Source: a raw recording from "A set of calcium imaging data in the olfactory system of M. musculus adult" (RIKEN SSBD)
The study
The authors use in vivo two-photon GCaMP imaging in adult mice to compare activity in the olfactory system during nasal airflow (natural breathing, artificial sniffing or continuous flow) and during odors at several dilutions.

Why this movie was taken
It is one trial of a series pairing benzaldehyde or valeraldehyde with periodic airflow (one artificial sniff per 0.6 s) or continuous airflow. From the file label, this trial is valeraldehyde 1:100 with continuous airflow; the odor itself may be pulsed. The signal is inferred to come from mitral/tufted cell dendrites in glomeruli of the olfactory bulb; the GCaMP variant is not recorded. Both panels show the same 509 x 24 µm strip. Top: fluorescence (gray). Bottom: dF/F against the mean of 47-52 s (black no change; red, yellow, white increasing rises; blue, cyan decreases), blurred by 4 µm. There are 207 frames, 0.106 s apart, each the mean of 3 scans, covering 47.0-68.8 s of a 76 s recording. Stimulus times are not recorded; odor onset at about 54 s is inferred from sampled trials of the series. No motion or bleaching correction, so tissue movement or drift can appear as dF/F change, and dim areas are noisy.

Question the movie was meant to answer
Does calcium signal along the strip change around the odor period under continuous airflow, and if so where, when and in which direction?

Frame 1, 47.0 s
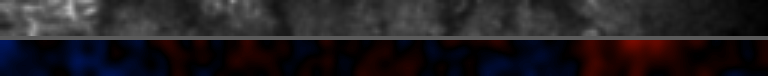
The strip probably crosses several glomeruli of the olfactory bulb, where sensory axons sharing one odorant receptor excite the apical dendrites of mitral and tufted cells. Those dendrites are the inferred GCaMP source: calcium enters when they depolarise and fire, so fluorescence reports bulb output, after local periglomerular and short-axon cells have shaped it. In other work, sensory neurons respond to airflow pressure as well as odor, and sniffing packages their input into rhythmic bursts. Continuous flow removes that packaging, so this trial asks whether valeraldehyde alone excites or suppresses each glomerulus, and whether the response lasts or adapts.

At present the network is at rest before odor, inferred to arrive near 54 s. Resting fluorescence divides into patches about a glomerulus wide, separated by darker gaps; the patch at one end is brightest and most finely textured, probably from denser labelled dendrites or better focus rather than greater activity. Calcium lies close to its baseline mean almost everywhere, slightly below it in that bright patch. The clearest rise, toward the dim opposite end, could be spontaneous dendritic firing, but a low baseline inflates noise and small tissue shifts there, so one frame cannot establish activity.

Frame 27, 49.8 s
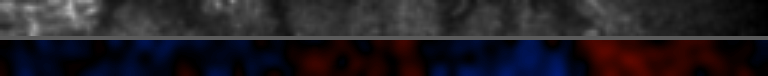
The glomeruli remain at rest, with calcium wavering around baseline, no patch holding a rise or fall and none pulsing with a sniff-like rhythm. Any drive from the continuous airflow is therefore steady or absent; a steady drive cannot show here, because the baseline is taken from this same airflow period. The patch toward the dim end, raised at 47.0 s, was back near its mean by 47.4 s, dipped around 48.8 s and is mildly raised again now, while its neighbour sits slightly low. The slight deficit in the brightest patch was equally transient.

These swings sometimes span a whole patch and stop near its edge, as expected if the mitral and tufted dendrites of one glomerulus share input and are coupled. Weak spontaneous activity is therefore possible. However, the first rise faded within about 0.4 s, fast for many GCaMP variants, and slight tissue movement could produce similar patches. This wavering sets the floor: a valeraldehyde response should be larger, or last longer, in the same glomerulus.

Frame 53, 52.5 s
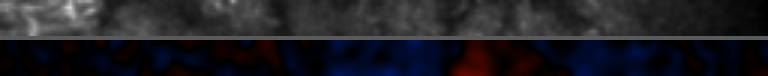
The glomeruli are still at rest: calcium has not climbed or fallen steadily in any patch, so the inferred mitral and tufted dendrites show neither a build-up nor a rhythm under continuous airflow, although a steady airflow drive would be hidden in the baseline. The rise toward the dim end was gone by 50.7 s, and that glomerulus is now slightly low. Its neighbour went from low to near baseline, dipped again at 52.1 s, then rose within about 0.4 s along its border with the dark gap.

Adjacent patches now show roughly the reverse of their signs at 49.8 s. Short-axon cells can carry inhibition between glomeruli, but patches were mixed and near baseline in between, so this looks more like independent wavering than a stable antagonism. A rise hugging a dark gap could also be brighter dendrites shifting into it. The wavering is only about 2-3% in every patch. With odor inferred near 54 s, this rise is probably not a valeraldehyde response unless it persists.

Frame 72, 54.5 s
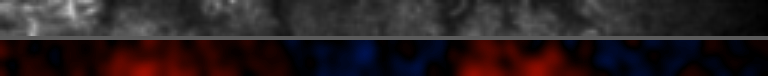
Two separated groups of glomeruli may be starting to respond to valeraldehyde: calcium rises by roughly 9% in the patch beside the brightest one and in the pair beyond the dark gap toward the dim end, while the glomeruli between them stay within their resting wavering, about 2% low. Both groups were still at baseline at 54.4 s and rose together within about 0.1 s, close to the inferred odor onset. The earlier rise along the gap spread across its patch by 52.8 s but was gone by 53.1 s, so it was not a lasting odor response.

Selective receptor input could excite these mitral and tufted dendrites and spare their neighbours. The middle deficit predates this rise and is no larger than noise, so it is not evidence of odor-evoked suppression. The brief rise at 52.8 s involved the pair but not the patch beside the brightest one, so the present joint rise is new as well as larger, which makes recurring tissue movement less likely. Only persistence would confirm a response.

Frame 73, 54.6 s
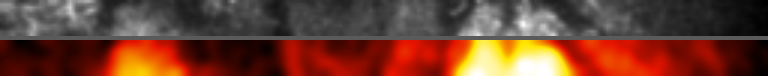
The glomeruli now respond strongly, most likely to valeraldehyde: within about 0.1 s calcium surges in the same two groups that began rising at 54.5 s. The pair beyond the dark gap leads by far, the patch beside the brightest one rises less, and both also brighten in the raw fluorescence without an obvious shift of their texture. This far exceeds the earlier wavering, so the weak rise was probably the response's leading edge rather than movement. So steep a rise suggests that many sensory axons released glutamate nearly together, driving mitral and tufted dendrites to fire and admit calcium, even without sniff-timed airflow.

The middle glomeruli have gone from slightly low to mildly raised, which weakens the idea of lateral suppression there. Weaker receptor input at this high concentration could explain it, as could out-of-focus light from active neighbours. The brightest patch barely changes, so the excitation is selective, perhaps reflecting receptors poorly tuned to valeraldehyde.

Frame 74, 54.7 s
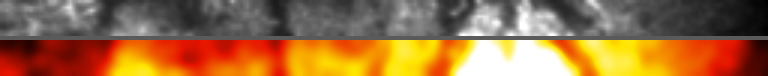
The valeraldehyde response now spreads to nearly every glomerulus in the strip: within about 0.1 s the middle patches and the tissue toward the dim end climb from weak to strong calcium rises, including the area beside the first dark gap, which was still near baseline. The pair that led is brighter in raw fluorescence too, but its dF/F has reached the top of the scale, so its further growth can't be judged there.

The middle glomeruli are therefore late rather than spared, which corrects the earlier emphasis on selectivity. Several dark gaps rise less than the patches beside them, and raw texture brightens in place, so many of these mitral and tufted dendrites are probably active themselves, although scattered light may contribute. In other work, better-matched receptors reach threshold sooner and concentrated odor recruits weaker ones, which would fit this staggered order. The brightest patch rises only modestly, perhaps partly because its high baseline reduces dF/F.

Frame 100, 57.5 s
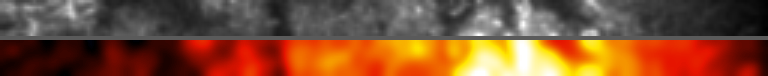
The glomeruli now follow a regular train of excitation: calcium in the middle glomeruli and the dim end swings up and down about every 0.6 s, with peaks near 54.8, 55.5, 56.0, 56.6 and 57.3 s. The middle patches rise to about 90-140% and fall back to 30-60% between peaks, so each decline is a trough rather than adaptation. The pair that led follows the same beat from a higher floor, still about 95% raised in its trough at 57.0 s. Mitral and tufted dendrites are probably driven by odor arriving in pulses, since the period matches the artificial sniff of this series and no rhythm was present before the odor. Their cells can follow odor pulses in other work (PMC9145232).

Timing differs between glomeruli. The patch beside the brightest one peaks about 0.1 s before the middle and weakens from about 60 to 40%. The unit between it and the next dark gap peaks near 90% at 54.9 s, decays by 56.1 s, then pulses weakly when the middle is low. The brightest patch also answers only at first, reaching about 40% at 54.9 s and nearly gone by 55.6 s. Receptor inputs of different latency could set these phases, as could inhibition from active neighbours.

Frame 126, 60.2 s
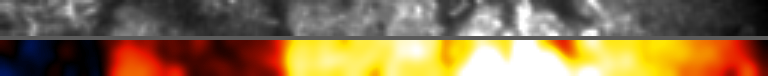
The glomeruli keep pulsing with the same 0.6 s period: the middle patches and dim end peak near 57.8, 58.4, 59.1, 59.6 and 60.2 s, making ten pulses since onset with little loss of strength. The pair that led beats in step from a standing excitation, its troughs sinking slowly to about 75-90% by 59.9 s, so calcium does not fully clear between pulses. So constant a period fits an imposed rhythm, most simply pulsed odor. Residual breathing and slow network feedback fit less well, because the clock equals the series' sniff interval and was absent before the odor.

The patch beside the brightest one still leads the middle by about 0.1 s, rising to about 30% and returning almost to rest between pulses. Its other neighbour, by the next dark gap, rises to about 20% when the middle falls, holding roughly opposite phase from pulse to pulse. That stable order points to fixed latencies of receptor input or to inhibition recruited by each pulse; sensory input reaches different glomeruli at different latencies in other work (PMC8059884). The brightest patch only flickers by a few percent around baseline, too little to show lateral inhibition.

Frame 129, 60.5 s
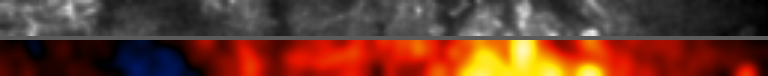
The glomeruli come off their tenth pulse together: calcium in the middle patches peaks at 60.2 s and falls from about 100-115% to about 30% within 0.3 s. The dim end falls too, and the pair that led drops to about 70-80%, remaining highest. Raw texture dims in place, so movement is unlikely. Mitral and tufted dendrites probably nearly stopped firing as receptor input paused or inhibition cut in, while calcium was cleared. The middle and dim end are now only as low as in earlier troughs, so this alone does not show whether the odor has ended.

The patch beside the brightest one falls first, as it has led every pulse, but now slips slightly below baseline where earlier troughs stopped just above it. Its neighbour by the next dark gap rises a little as the middle falls, keeping its opposite phase. The brightest patch stays within its resting wavering, so it gives no sign of release from lateral inhibition.

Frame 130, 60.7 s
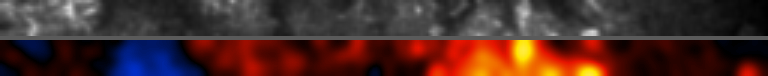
The glomeruli now fall below the floor of every earlier trough, so the pulse train is probably over rather than pausing. Within about 0.1 s calcium in the middle patches and the dim end drops from about 30% to 5-15%, close to rest, while the pair that led drops to about 40-50%, with its hottest spots on the brightest processes in the raw image. Mitral and tufted firing has probably largely stopped in the weaker glomeruli, with pumps and buffers clearing calcium. The pair may keep some drive, or simply have more calcium left to clear.

The patch beside the brightest one sinks further below baseline across its whole width and stops at its border, so its dendrites may be firing less than at rest, through periglomerular or short-axon inhibition or loss of ongoing receptor drive. Drift or slight movement remains possible until the deficit lasts. Its neighbour now fades with the others instead of holding its opposite phase.

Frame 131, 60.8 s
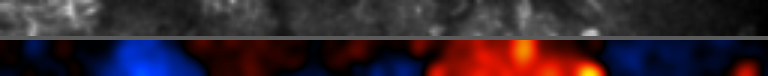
The glomeruli miss their next pulse: about 0.6 s after the last peak, when the middle should be climbing again, calcium there only settles to baseline with mixed signs, so the rhythmic odor drive has stopped. In places it falls below rest. Over about 0.1 s the patch beside the brightest one sinks deeper and its raw fluorescence dims slightly, so this decline has now built over several frames rather than flickering. Its mitral and tufted dendrites probably fire less than before the odor. Because the deficit deepens while neighbouring excitation is fading, lateral inhibition that simply tracks those neighbours fits poorly. Slow GABA release, after-hyperpolarisation following their own earlier firing, or reduced receptor input fit better, and residual calcium could have hidden the suppression until now. Slight movement is still possible.

The dim end also crosses from slightly raised to slightly low, but noise there makes that weak evidence. The pair that led keeps declining yet stays clearly raised up to its border, so it either holds some drive or is still clearing a larger calcium load.

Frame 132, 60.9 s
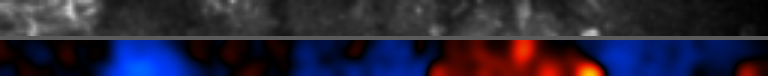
The pair that led now loses most of its remaining excitation. Over about 0.1 s calcium falls across its interior, reaching near baseline in one spot, while small hot spots persist on bright processes at its centre and far border. This continuing fall favours clearance of a large calcium load over sustained receptor drive, though a few dendrites may still be active, and a slight shift of bright processes could exaggerate those spots.

Suppression is meanwhile becoming more widespread: the middle glomeruli beside the pair slip from mixed signs to slightly below baseline, and the dim end sinks further. Calcium clearance alone should stop at rest, so an undershoot suggests that spontaneous mitral and tufted firing is reduced, probably by lingering GABA release or after-hyperpolarisation. The patch beside the brightest one holds its deeper deficit, whereas the brightest patch stays near baseline, arguing against uniform bleaching. Local focus drift remains possible, and the new deficits are still shallow.

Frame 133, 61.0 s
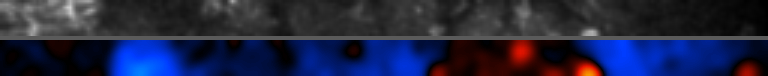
Calcium falls below rest along nearly the whole strip as the pair that led gives up most of its excitation. In about 0.1 s the pair's interior fades towards baseline and one small area dips just below it, which supports clearance over continued receptor drive. A few hot spots remain on bright processes. Several lie along the same long edge of the strip, including one in the otherwise suppressed dim end. They became brighter over the odor pulses and have declined smoothly since the last one while staying in place, so slower calcium clearance in a few processes explains them better than a sideways shift.

The middle glomeruli and dim end sink further, and the unit beside the dark gap turns slightly low. The deepest deficit stays in the patch beside the brightest one, which responded more weakly than the pair, so after-hyperpolarisation scaled to each glomerulus's own firing fits poorly; lingering inhibition or lost receptor input is more likely. The brightest patch stays at rest, which argues against a strip-wide focus change.

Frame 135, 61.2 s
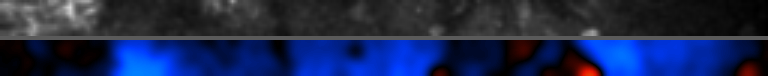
The pair that led now joins the undershoot: over about 0.2 s its interior slips from weakly raised to patchy and slightly below baseline. Its central hot spot fades steadily while the bright process beneath stays in place, so this was probably residual calcium being cleared from dendrites rather than tissue shift. The spots along the long edge fade too, two to four times more slowly than the surrounding patches, as if those processes were more heavily loaded or clear calcium less quickly.

Suppression deepens in the middle glomeruli and in the dim end just beyond the pair, while the deep deficit beside the brightest patch widens. The weakest responder among these fell below rest first and the strongest last, as expected if reduced firing is shared and emerges once each glomerulus clears its calcium. Lingering GABA release or lost receptor input could produce it. The dim end's deficit now nearly matches the deepest one, weakening my earlier case against after-hyperpolarisation, although low baseline exaggerates it. The brightest patch is back around baseline, so uniform focus drift is less likely.

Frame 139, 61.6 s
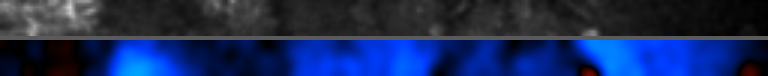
The glomeruli settle into a shared undershoot: the pair that led, the last to give up its excitation, now lies below rest across nearly its whole interior. Its central hot spot is gone by 61.3 s and the one at its far border fades steadily to a faint remnant while the bright process stays in place, as expected from slow calcium clearance.

Elsewhere the fall has slowed. The deficits beside the brightest patch, in the middle glomeruli and in the dim end mostly hold their depth and borders for about 0.4 s, as expected if clearance is nearly complete and mitral and tufted firing stays reduced. The strongest responder has the shallowest undershoot among these, which again fits lingering inhibition or lost receptor input better than after-hyperpolarisation scaled to prior firing, unless leftover calcium still masks it. The brightest patch wavers around baseline, so strip-wide bleaching remains unlikely.

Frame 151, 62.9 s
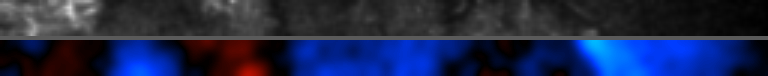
The glomeruli now leave the shared undershoot at different rates. The pair that led stays slightly low until about 62.5 s, then returns to mixed signs around rest by 62.9 s. Leftover calcium was probably not masking a deeper deficit there, since clearing it should have lowered the signal further. The patch beside the brightest one recovers only partly and the middle glomeruli barely do, while the dim end stays deeply low, although its low baseline exaggerates that.

The strongest responder thus recovers ahead of weaker ones, which again fits poorly with after-hyperpolarisation scaled to firing. Deficits outlasting a second suggest lost tonic input or slow inhibition, perhaps GABA-B receptors curbing sensory axons. In other work, calcium decreases in mitral and tufted cells nearly always come with less glutamate reaching their dendrites (PMC8059884), which favours reduced input. Local drift remains possible.

The unit beside the dark gap goes from slightly low to clearly raised, building from 62.0 s to about 10%. Its dendrites probably resume spontaneous firing or rebound, since this is about twice its largest swing before the odor and lasts longer.

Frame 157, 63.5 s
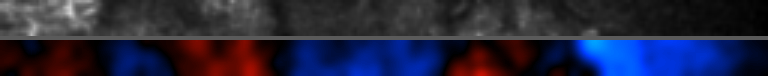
The glomeruli keep leaving the undershoot unevenly, and two are now slightly above rest. The patch beside the brightest one regains much of its lost calcium in small steps, clearest from 63.4 to 63.5 s, and its deficit retreats from the side facing its raised neighbour. Its mitral and tufted dendrites are probably firing again as inhibition wanes or receptor input returns, although light from that neighbour could contribute.

The neighbour beside the dark gap has stayed near 10% above rest since about 62.6 s, far longer than the brief rises before odor; rebound firing is possible. The pair that led rises in patches, dips at 63.3 s and rises again, consistent with resumed spontaneous activity but still weak.

The middle glomeruli recover only slightly. The dim end recovers slowest, from about 34% to 29% below rest, its deficit keeping the same sharp, slanted border. A repeat trial in this strip leaves the same deficit behind the same border, and benzaldehyde lowers this patch during the odor itself, so persistent suppression is more likely than a chance focus shift.

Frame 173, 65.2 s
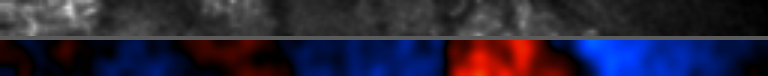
The pair that led the odor response now climbs above rest while most other glomeruli stay low or drift back. Its calcium rises unevenly, strengthening by 64.7 s, easing at 64.9 s and reaching about 20% at 65.2 s, when the rise fills nearly the whole pair and stops sharply at the dark gap. The rise is strongest on bright processes that brighten in place, so its mitral and tufted dendrites are probably firing more than before the odor. Disinhibition, rebound or lingering valeraldehyde at well-matched receptors could each drive that; it remains far weaker than the odor response. A repeat trial produces the same late rise in the same pair, so a chance focus change is an unlikely cause.

The unit beside the dark gap fades to barely raised, so its earlier rise was transient, fitting rebound better than steady drift. The patch beside the brightest one stalls slightly below rest, and the middle glomeruli remain modestly low. The dim end is still about 24% low but recovering slowly behind its unchanged slanted border, as expected of suppression that wears off.

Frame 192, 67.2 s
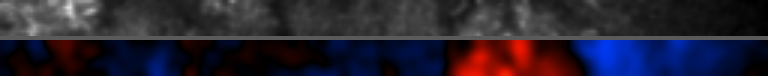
The pair that led the odor response now holds a standing rise above rest for the whole 2 s, at roughly 10-25%. Calcium on its central bright process peaks near 66.4 s and then eases, but this is a small fluctuation on a layout that hardly changes. Tonic mitral and tufted firing, driven by lingering valeraldehyde or reduced inhibition, could sustain it. A slow focus shift is less likely, because the dim end beside it is not holding steady but recovering, and the brightest patch stays near rest. A small process at the pair's long edge also becomes clearer from 66.3 s while the central one fades, as slight displacement or independent dendritic activity could produce.

The middle glomeruli remain modestly low, but by 67.2 s those nearest the dark gap reach about baseline, consistent with fading suppression. The unit beside that gap has lost its rise and wavers around rest. The dim end's deficit eases from about 24% to 18%.

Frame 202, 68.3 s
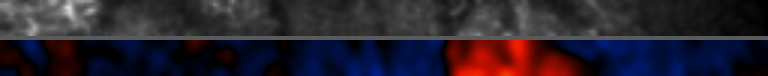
The dim end keeps escaping its long suppression, now in an uneven step: the tissue just beyond the pair is still about 17% low at 68.1 s, then rises over two frames to about 7% low by 68.3 s. Raw fluorescence brightens faintly there while the small process at its border stays nearly in place. Mitral and tufted dendrites admitting calcium as they resume firing could produce this, and it follows the patch's slow recovery over the preceding seconds, but the size of the step in such dim tissue may be partly noise.

The pair that led keeps its rise, easing slightly around 67.7-68.0 s and strengthening again as the deficit lifts. A single focus shift causing both should have relaxed in both, so tonic firing in the pair is the likelier reading.

The middle glomeruli slip modestly low again, though by no more than a few percent, which is near their resting wavering. The patch beside the brightest one fluctuates between low and near baseline.

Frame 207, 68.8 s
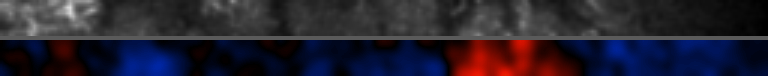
The dim end gives back part of its last step: its calcium falls to about 15% low by 68.5-68.6 s and is about 8% low at 68.8 s. The step at 68.3 s was therefore partly fluctuation, but on top of a slow recovery that has brought this patch most of the way back from its deepest deficit. The pair keeps its rise of about 15-20% on the same bright processes, with only brief strengthening at 68.4 s. Lingering odor drive or disinhibition of its mitral and tufted dendrites could explain that, and a repeat trial ends with the same rise, so chance drift is an unlikely cause.

The patch beside the brightest one slips lower from 68.4 s, deepest at 68.8 s, while its neighbour stays near rest. Lingering inhibition or weaker input could again reduce its firing, though it has wavered similarly since 65 s. The middle glomeruli are only about 5% low, close to rest.

Thus, under continuous airflow, odor probably arrived in pulses and evoked a strong, glomerulus-specific train of excitation, then a widespread undershoot with uneven recovery that has nearly but not fully resolved by the end.

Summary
In each olfactory bulb glomerulus, sensory axons sharing one receptor excite mitral and tufted dendrites, the inferred source of this calcium signal, while periglomerular and short-axon cells shape their output. From 47 to about 54.4 s the glomeruli only wavered by a few percent, with no sniff-like rhythm under continuous airflow. At 54.5 s, close to the inferred valeraldehyde onset, calcium rose in two separated groups, and by 54.7 s nearly the whole strip was excited, most strongly the pair that led. The middle glomeruli and dim end then pulsed ten times, 0.6 s apart, until 60.2 s; the pair pulsed in step on a high standing excitation. The brightest patch responded only in the first second. The next pulse failed at 60.8 s and excitation collapsed. Weaker glomeruli reached or passed below baseline by 61.0 s and the pair by 61.2 s, probably as firing fell and dendrites cleared calcium. Recovery was uneven: the pair rose above rest from about 63.5 s and stayed there, the middle glomeruli returned nearly to rest, and the dim end was slowest, still about 10% low at the end.

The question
Yes, the signal changes around the odor period. It increases strongly along almost the whole strip from 54.5-54.7 s to about 60.5 s, largest in the leading pair and brief in the brightest patch (about 40% at 54.9 s). A decrease follows, first beside the brightest patch at 60.6 s, broad by 61.0 s and deepest at about 61.7-62.6 s (roughly 20-35%, except 12% in the pair). Raw texture shifts by less than 0.5 µm, and the brightest patch returns to rest, so sideways movement and bleaching explain neither change. A repeat valeraldehyde trial of the same field shows the same increase, undershoot and late rise in the same glomeruli, and benzaldehyde leaves a different pattern there, so chance focus drift is unlikely; a stimulus-locked one is not excluded. Without stimulus times or a no-odor trial, valeraldehyde as the cause is not proven. Steady drive by the airflow itself cannot be judged, because the baseline was taken during it.

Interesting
First, excitation pulsed at 0.6 s despite continuous airflow. The period equals the series' artificial sniff, recurs in the repeat and in continuous-airflow benzaldehyde trials, and is absent before odor, so pulsed odor is the simplest cause. Mitral and tufted cells can follow odor pulses in other work (PMC9145232). I am confident of the rhythm, moderately of its source; record odor concentration and nasal pressure with each pulse.

Second, glomeruli kept different phases of one beat: the patch beside the brightest led the middle by about 0.1 s, and the adjoining unit ran roughly opposite. Both recur in the repeat. Input latency or inhibition could set this; image sensory-axon release while blocking GABA receptors. Confidence in the phases is high, in the cause low.

Third, the undershoot did not scale with excitation: the strongest responder had a shallow deficit, recovered early and then stayed above rest. That favours lost sensory input or lingering inhibition over after-hyperpolarisation scaled to firing; suppressed mitral and tufted cells usually receive less glutamate in other work (PMC8059884). Confidence is moderate. Image glutamate on these dendrites with and without GABA-B blockade, and use blank trials and faster odor clearance to test whether lingering odor holds the pair up.

